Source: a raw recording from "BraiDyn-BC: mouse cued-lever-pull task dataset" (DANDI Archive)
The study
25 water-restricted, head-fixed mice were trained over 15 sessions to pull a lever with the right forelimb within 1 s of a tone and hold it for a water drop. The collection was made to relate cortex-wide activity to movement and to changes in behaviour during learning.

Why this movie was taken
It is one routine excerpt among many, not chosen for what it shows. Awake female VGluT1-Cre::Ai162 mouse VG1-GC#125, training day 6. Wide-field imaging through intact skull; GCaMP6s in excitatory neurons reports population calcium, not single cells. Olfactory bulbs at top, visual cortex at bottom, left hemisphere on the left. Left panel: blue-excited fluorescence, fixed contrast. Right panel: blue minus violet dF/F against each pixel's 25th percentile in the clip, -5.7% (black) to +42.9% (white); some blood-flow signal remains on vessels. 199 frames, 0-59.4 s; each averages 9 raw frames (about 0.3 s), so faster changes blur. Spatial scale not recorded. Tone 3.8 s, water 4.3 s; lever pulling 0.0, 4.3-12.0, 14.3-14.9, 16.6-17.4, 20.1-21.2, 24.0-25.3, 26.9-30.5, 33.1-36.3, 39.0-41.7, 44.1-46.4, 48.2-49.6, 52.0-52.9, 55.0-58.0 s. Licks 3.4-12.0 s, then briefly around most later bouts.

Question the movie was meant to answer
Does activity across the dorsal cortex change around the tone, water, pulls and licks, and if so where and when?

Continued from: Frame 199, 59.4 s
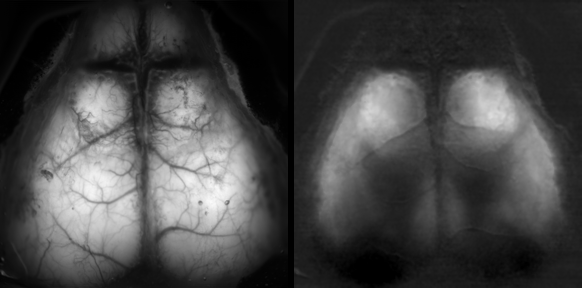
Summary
Excitatory populations of the dorsal cortex switch between a few shared, mostly bilateral patterns as this mouse moves. Before the tone, weak patterns drift across cortex (0-3.3 s). At 3.6 s, as licking starts, both hemispheres rise together; they stay high to 4.8 s and fall by 6.0 s while pulling and licking continue. Somatosensory cortex near the forelimb area is then over twice as active on the left (3.9-4.2 s), as a right-forelimb movement predicts.

Most later pulls repeat a cycle. Anterolateral frontal and lateral somatosensory cortex surge near onset (16.5, 24.0, 26.7, 33.0, 44.1, 51.9, 54.9 s). Paired foci, probably hindlimb/trunk somatosensory or adjoining parietal cortex, rise with the surge (20.4, 24.0 s) or up to about 1 s later (40.2, 56.7 s) and outlast it (28.5, 45.6 s). Between pulls the foci fade, and frontal activity sometimes returns before the next pull. Frontal and lateral cortex also rise within pulls at logged licks (29.4, 35.7, 56.1 s) and once with no pull or lick logged (59.4 s), so movement episodes explain the pattern better than lever holding. Raw blue fluorescence rises as strongly as the corrected signal and the brain shifts by no more than about a tenth of a pixel, so the tissue surges are mainly neuronal; the sinus and veins still carry blood signal.

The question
Partly answered. Activity clearly changes around pulls and licks: frontal and lateral cortex near onset (16.5, 24.0, 44.1 s), and the paired foci during pulls (28.5, 45.6 s). Frontal activity precedes some pulls (23.7, 32.7, 43.8, 54.3 s), consistent with preparation. The cortex-wide rise at 3.6 s starts with licking, and frontal cortex is near its peak at 3.9 s, before water and pulling at 4.3 s, so those did not start it; the tone at 3.8 s may still share the rise. A similarly broad surge at 51.9 s needed neither tone nor water. In another session of this mouse, nine unanswered tones were followed by no consistent frontal or visual change, so a strong response to the tone alone is unlikely. Licks accompany most pulls, but they part in places: licks during a held lever (29.2, 35.3, 56.3 s) bring frontal and lateral rises without an immediate rise in the foci, whereas the 54.9 s pull onset, without a logged lick, recruits frontal, lateral and parietal cortex together. These are few cases. One clip cannot show learning.

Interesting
1. The olfactory bulbs brighten late in pulls (28.5, 45.6, 58.2 s), on average about 1.2 s after pulling starts, and usually dim before or with frontal surges (26.4, 53.7, 59.4 s), although at 40.2 s both were active. The same course appears in raw blue fluorescence. Sniffing may be coordinated with action; bulb output neurons follow the sniff rhythm in other mice even without odour (PMC7378796). The pattern is fairly secure, its cause a guess; record respiration and test whether it predicts bulb signal better than pulls do.

2. The foci strengthen or hold while their surroundings fall (45.3, 57.6 s), favouring fresh input over slow calcium decay. Across 2 s bins they follow the load sensor more closely (r about 0.7) than frontal cortex does (about 0.4), fitting limb or trunk feedback, but load and pulling rise together. Confidence is moderate, weakened because the left focus vanished during a pull at 55.8 s. Video limb tracking, somatosensory mapping and passive limb movement would test this.

3. Medial frontal and probable barrel patches light up together between pulls (23.1, 37.5, 42.6, 50.7 s), with no pull or lick logged and mostly little body movement, perhaps during whisking. Without a whisker record confidence is low to moderate. In other mice silencing whisker motor input to barrel cortex left its whisking activity unchanged (PMC10860602), so shared drive is as likely as a direct loop. Whisker video and whisker-evoked mapping would test it. The briefest surges, bilateral and frontolateral, also warrant an electrical recording, because brief aberrant synchrony occurs in some other GCaMP6 lines (PMC5604087).

